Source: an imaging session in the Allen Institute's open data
# A different cast for each kind of stimulus at the top of mouse visual cortex

In this mouse, the uppermost excitatory neurons of primary visual cortex took turns. A few dozen fired throughout a display of flashing spots and fell almost silent when it ended. Another few dozen took over for photographs, others for a film, and others for a small patch of moving stripes. When each kind of display came back, up to 45 minutes later, its own cast came back with it. The cells were mixed together in one small piece of tissue.

The mouse also ran an experiment that nobody had planned. The striped patch happened to lie off to one side of the place these cells watched, and the animal kept moving its eyes. Her glances carried the cells' view further onto the patch or off it. The stimulus largely decided which cells fired, while the eyes and legs changed how strongly. Running nearly doubled activity, and eye position changed the patch response more than twofold.

## The tissue and the experiment

Layer 2/3 of primary visual cortex combines input from layer 4, from its own neighbours and from other areas, and sends the result to higher visual areas. This session sampled its top edge, in six planes from 50 to 130 µm deep, where the nearly empty layer 1 gives way to packed cell bodies. After cells seen twice were counted once, 408 excitatory neurons remained, only 20 of them in the two shallowest planes. They carried the calcium indicator GCaMP6s and were imaged six times a second. "Activity" here means firing inferred from that signal, and cells that never fired were probably missed.

The mouse, a six-month-old female from the Allen Institute's V1 Deep Dive project, was head-fixed on a wheel for an hour with no task. She saw five kinds of stimulus, each in two separate blocks: full-screen drifting gratings, the same gratings in a patch, scattered bright and dark spots, flashed natural pictures (12 in the first block, 118 in the second), and a 30-second film. There were also five minutes of grey screen. She ran 18% of the time, in short bouts that sometimes reached 80 cm/s. Visual angles below assume the protocol's usual sizes, about 9° for a spot and 30° for the patch. Eye movements are scaled by how far they shifted the cells' view of the spots.

## 1. Each kind of stimulus recruits its own cells

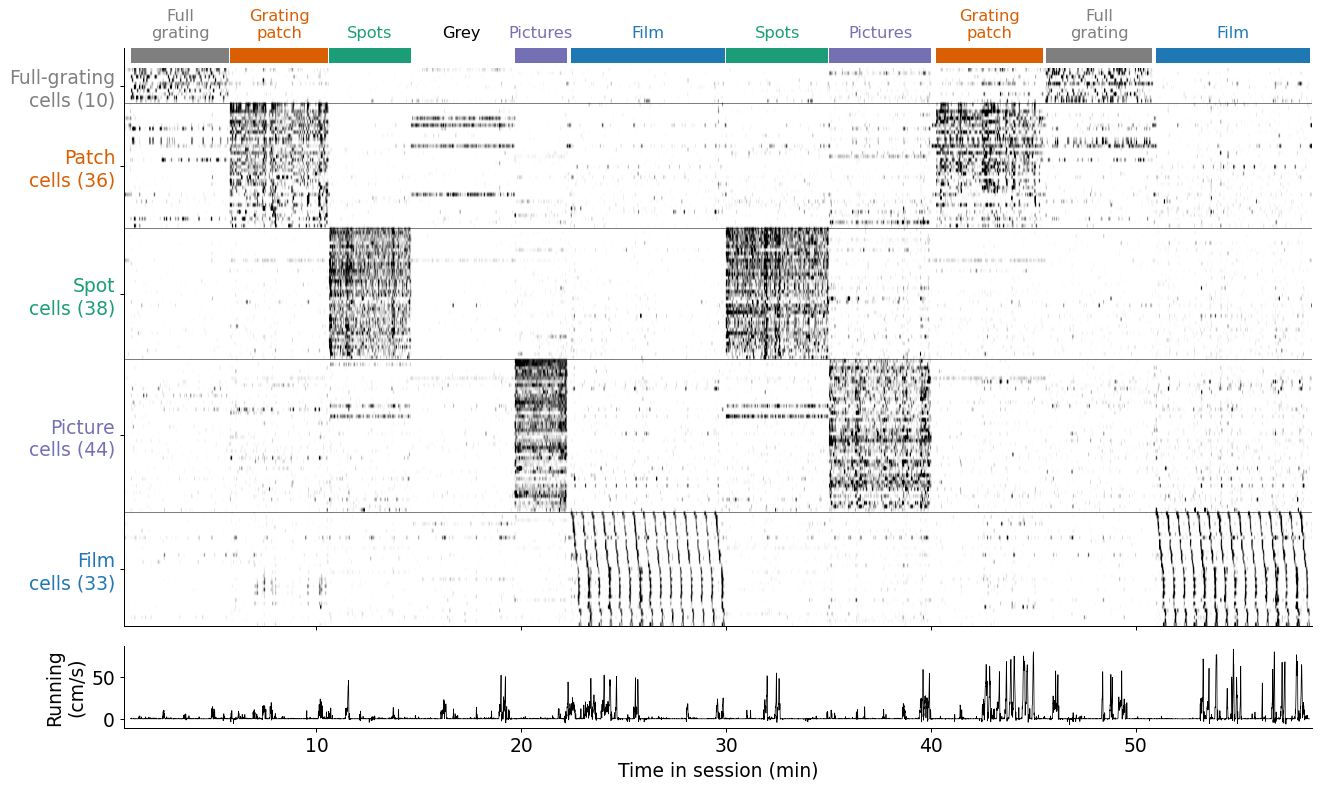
Each row above is one cell, and dark marks show activity. These 161 cells were strongly active in the first block of at least one stimulus, averaging more than about six times the population's grey-screen level. They supplied 74% of all activity during stimulation. They are grouped by first-block preference alone, so the later blocks are an independent test.

In those later blocks, 154 of the 161 preferred the same kind of stimulus again. The median cell gave 88% of its activity to that one kind, where an even split would give 20%. For any one kind, between 9 and 26 cells produced half of the activity of all 408. A handful of the patch cells, three of them in the shallowest plane, fired about as much on blank grey. Pictures and the film silenced them, and the patch seems merely to have spared them.

The 38 spot cells were the most exclusive. They were typically more than ten times as active for spots as for pictures or the patch. Thirty-six of them had a receptive field, a screen location where a spot reliably drove them. Spots revealed such a field in only one of 36 patch cells and one of 33 film cells. A spot map of this tissue thus describes a minority, most of which does little else.

Drift and running do not explain the division. Across all cells, activity in two blocks of the same kind had rank correlations of 0.55 to 0.85. Between different kinds the range was −0.25 to 0.23, and the pattern held when the mouse was still. It also survived heavier subtraction of the glow from surrounding axons and dendrites, the neuropil. No cast clustered horizontally. There was a modest bias with depth: spot and picture cells made up 33 of the 47 strongly active cells in the deepest plane, but one of ten in the top two.

Two results argue against calling these five cell types. First, the two halves of the film recruited largely different cells (rank correlation 0.30), so "film cells" are a collection of cells that each like a particular moment. Two halves of the picture set, by contrast, recruited much the same cells (0.85). Second, weak responses were widespread. Some stimulus detectably modulated more than three-quarters of all cells, and cells tuned to both patch and pictures were about as common as chance predicts. The division concerns strong firing.

Calcium imaging is known to miss isolated spikes and amplify bursts (Siegle and colleagues, 2021), so it sharpens such contrasts. The probable mechanism is a high threshold: a cell bursts only when size, pattern and timing all suit it. As a guess, spot cells need an isolated small object, and picture cells need the abrupt change of a whole scene.

## 2. Eye position changes the response to an unchanged patch more than twofold

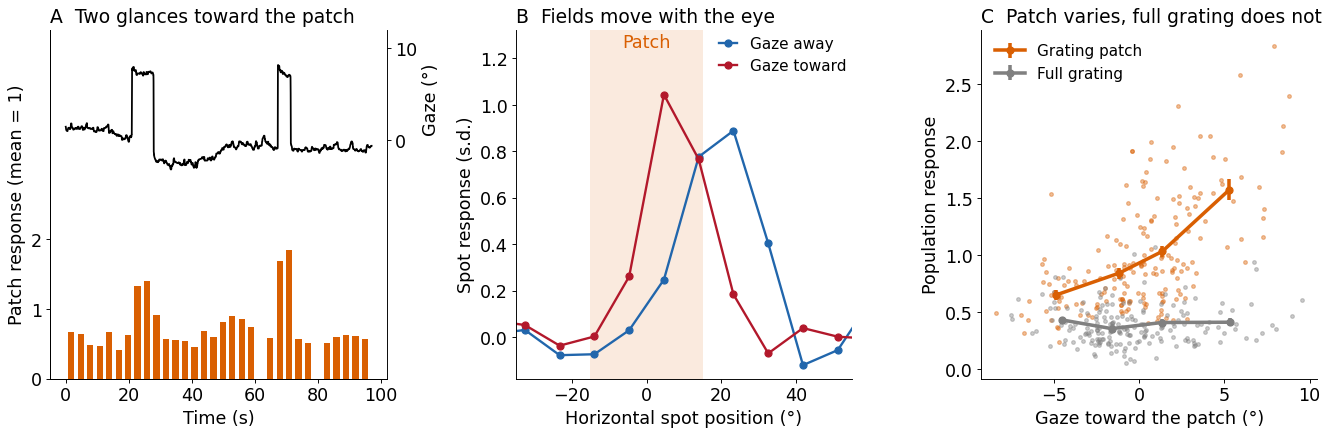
The mouse made 331 rapid eye movements, or saccades, about six a minute. Their median size was roughly 7°, and the eye often held its new position for several seconds (A). The cells' receptive fields travelled with it (B). Among the 53 cells with mapped fields, the average field lay about 18° to the side of the patch's centre when gaze was turned one way, and 8° when it was turned the other. Allowing for eye position improved the prediction of spot responses in a held-out block for 51 of the 53.

At the usual gaze the fields sat about 15° from the centre, on the rim of the patch. Small eye movements therefore mattered a great deal (C). The population response was 2.5 times larger with gaze about 5° toward the patch than with gaze about 5° away. On average, a single saccade toward the patch raised activity by 34% over the next three seconds, and a saccade away lowered it by 21%.

Eye movements accompany arousal, but arousal does not account for this. The ratio was still 2.2 on trials without running or saccades. The dependence appeared in both patch blocks, with rank correlations of 0.65 and 0.70. For full-screen gratings, which cover the fields wherever the eye points, the correlation was 0.01. Of 77 cells with a clear, tuned patch response, nearly half grew significantly with gaze toward the patch and about one in ten shrank, after allowing for running and pupil size.

The likely mechanism is simple geometry. These cells are anchored to the retina, and the eye changes how much of the patch falls on their part of it. Much of what looks like an unreliable response was probably a faithful report of a changed retinal image. The effect was not confined to the patch: during repeated pictures, a gaze shift of about 6° changed the activity of 9 of 40 active cells more than twofold.

## 3. A full screen of stripes silences most cells that like the patch

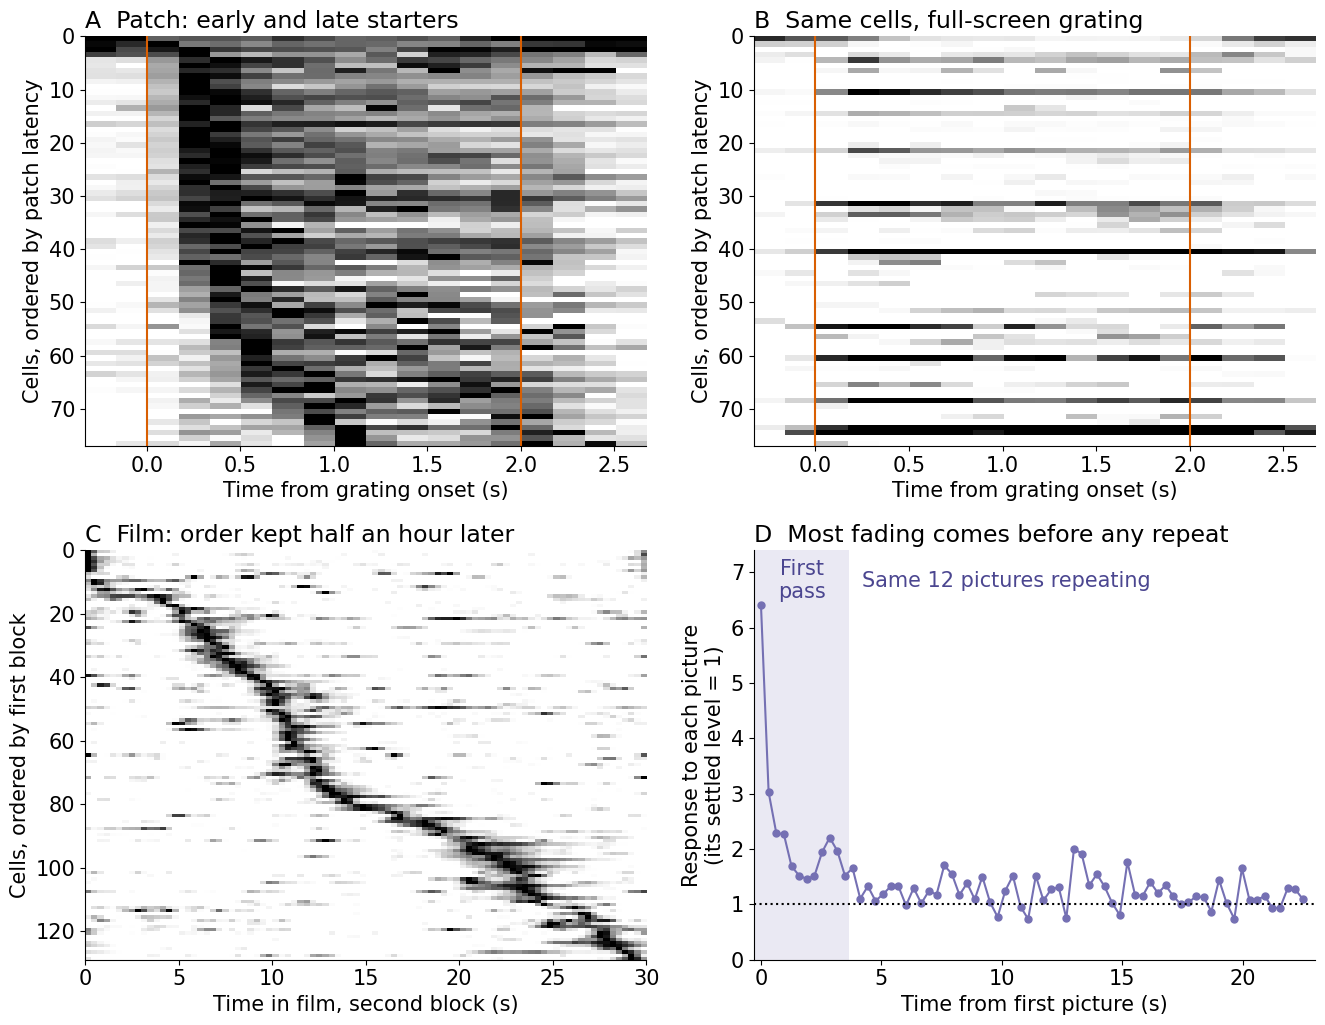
Even off-centre, the patch drove 2.6 times more population activity than the same gratings filling the screen. Its advantage ran from 1.5-fold with gaze away to nearly fourfold with gaze toward it, and it won whichever was shown first. For single cells the contrast was often close to total (A and B above). At its own best direction and stripe width, the median patch-responsive cell kept only 3% of its response when the grating filled the screen. Of the 77 cells, 63 lost more than half and 49 lost more than nine-tenths.

Most cells did not fire briefly and then get shut down. Among the 42 fastest responders, the median full-screen response was at most about 5% of the patch response even at 0.17 to 0.33 seconds after onset. A few early spikes could have gone unseen, but in most cells the loss was nearly complete by the time the patch response would have appeared. The neuropil response was also halved, so the effect reached well beyond the identified cells.

Some cells went the other way. Fifty-three responded clearly to full-screen gratings, and 40 of those gave less than half as much to the patch. They may prefer large stimuli, or their fields may simply have missed it.

This loss of response to large stimuli is called surround suppression. Other work attributes much of it in layer 2/3 to somatostatin-expressing inhibitory neurons that pool activity over a wide area (Adesnik and colleagues, 2012). That circuit probably contributes here, though no inhibitory cells were recorded. A response to the patch's edge may contribute too, because the mapped fields straddled the rim even with gaze toward the patch.

Running has been reported to weaken surround suppression (Ayaz and colleagues, 2013). It did not do so detectably here. The patch's advantage was 2.4-fold at rest and 2.6-fold during running, although only 29 full-screen trials included running.

## 4. Cells fire in a repeatable order

Spot responses reached half their peak about 0.16 seconds after the flash, roughly one imaging frame, for bright and dark spots alike. Patch responses were more spread out (A above). The median cell reached half its peak at 0.22 seconds, the fastest tenth by 0.14 seconds, and the slowest tenth after 0.78 seconds. Fifteen of the 77 took more than half a second.

Cells tended to keep their place in this order between blocks 35 minutes apart (rank correlation 0.55). Stronger responders were somewhat earlier, and depth made no detectable difference. The spread need not mean that early cells drive late ones. The stripes took a second to complete a cycle, so a late cell may just have been waiting for the right stripe to enter its field.

The film drew out a longer sequence (C). Among 129 cells with a clear film response, the median cell was above half its peak for only 1.3 of the 30 seconds. About half an hour later, 78% peaked within one second of their earlier time, against 10% by chance. The sequence was uneven, with many cells crowded at the film's start, near 10 to 12 seconds and again near 21 to 24. Particular features passing through the fields probably set this order. Most cells kept their moment through the animal's eye movements and running.

## 5. The response to pictures fades within seconds, mostly before any repeat

In the first picture block, twelve pictures cycled 40 times in a fixed order, each pass lasting 3.8 seconds. Population activity fell to 55% of the first pass on the second and settled near 43%. The steepest fall came before any picture had been repeated (D above). The opening picture, which ended five minutes of grey, drew about six times its settled response. The last eight pictures of that same pass drew only 1.7 times theirs, and the second pass 1.2 times. The mouse was still during this decline, and the neuropil declined too.

Recognition of repeated pictures can therefore explain only part of it. The same twelve pictures did drive about 1.7 times more activity when they later appeared among 118, again with the mouse still, but most stimuli were somewhat more effective later in the session. Activity also roughly halved early in the second spot block, although the mouse was still and the pattern of spots kept changing.

General adaptation, such as the depression of synapses in constant use, is the simplest explanation, and a part specific to repetition remains possible. Late in the twelve-picture block the mouse began to move, and those five passes averaged 76% of the first. That is about 1.7 times the settled level, the ordinary boost from running, so it need not mean that the adaptation had reversed.

## 6. Running amplifies whichever cast is active

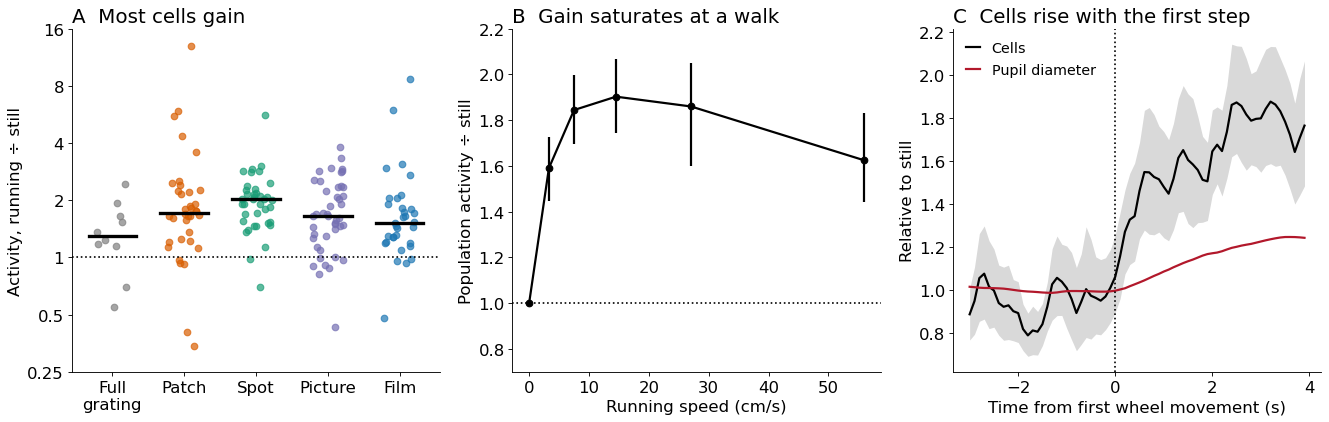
With the stimulus matched, population activity was 1.8 times higher during running than at rest. Other treatments of the calcium signal gave 1.6 to 1.7. The effect on single cells was strikingly one-sided (A). During their preferred stimulus, 107 of the 161 strongly active cells increased significantly and only two decreased, no more than chance would give.

The median gain was 1.7, and the middle 80% of cells ranged from no change to 2.8. Spot cells gained most, about twofold, and the ten full-grating cells least, about 1.3-fold. A cell's gain was moderately stable from one block to the next (rank correlation 0.50).

Running did little without a visual response to work on. On the grey screen most of these cells stayed nearly silent whether or not the mouse ran. The whole population rose by only about a quarter from a very low base, though that rests on 43 seconds of running. This dependence on the stimulus also argues against brain motion as the source of the effect.

Speed hardly mattered (B, with 95% intervals). Gain was already 1.6 at 2 to 5 cm/s, reached 1.8 to 1.9 between 5 and 40 cm/s, and was 1.6 in faster sprints. Pupil-linked arousal explained only part of it. Over the same range of moderately wide pupils, activity was 1.2 times the resting average when the mouse was still and 1.8 times when she ran. Gain remained 1.7 away from saccades.

The population therefore behaves as if running throws a switch that multiplies visual drive. A common explanation is that running excites VIP-expressing interneurons, which inhibit somatostatin cells and so release excitatory cells. Recordings during visual stimulation complicate that account, because somatostatin cells can also become more active with running (Pakan and colleagues, 2016; Dipoppa and colleagues, 2018). Higher gain with undiminished surround suppression, as seen here, would fit a rise in excitation and inhibition together. That is an inference only.

## 7. The cells give no detectable warning that the mouse will run

Across 54 starts from rest, activity stayed flat until the wheel first moved (C above). In the window from 0.6 to 0.1 seconds before that movement it was up by 5%, with a 95% interval from −12% to +24%. The neuropil showed no reliable lead either. Eight individual cells seemed to anticipate starts, but random quiet moments yielded up to nine.

Once the wheel turned, the cells were quick. They completed half their rise within about 0.5 seconds, whereas the pupil needed 1.3 seconds to complete half of its dilation. The widening pupil is thus too slow to cause the early gain by letting in more light. A signal arriving together with the movement, perhaps neuromodulatory, probably acts on both.

The eyes joined the same act. A saccade fell within half a second of 16 of the 54 starts, about three times the chance rate. Overall, 82% of saccades came within about a second of some wheel movement, periods that made up 37% of the session. In other work, saccades in head-fixed mice accompany attempts to turn the head (Meyer and colleagues, 2020). Many of these glances were probably part of whole-body orienting, and nothing here shows that the mouse meant to look at the patch.

## What this piece of cortex does

In one mouse over one hour, the top of layer 2/3 reported each kind of visual input through a small, stable and largely separate set of strongly firing cells. It responded little to full-screen stripes, and its response to a stream of pictures or spots faded to about half within seconds. When the animal moved, two things changed together: the eyes altered what the cells saw, and running amplified their answer.

The session cannot say whether the casts last for days or send their output to different targets. It also leaves open how many of the quieter cells were waiting for a stimulus that was never shown.

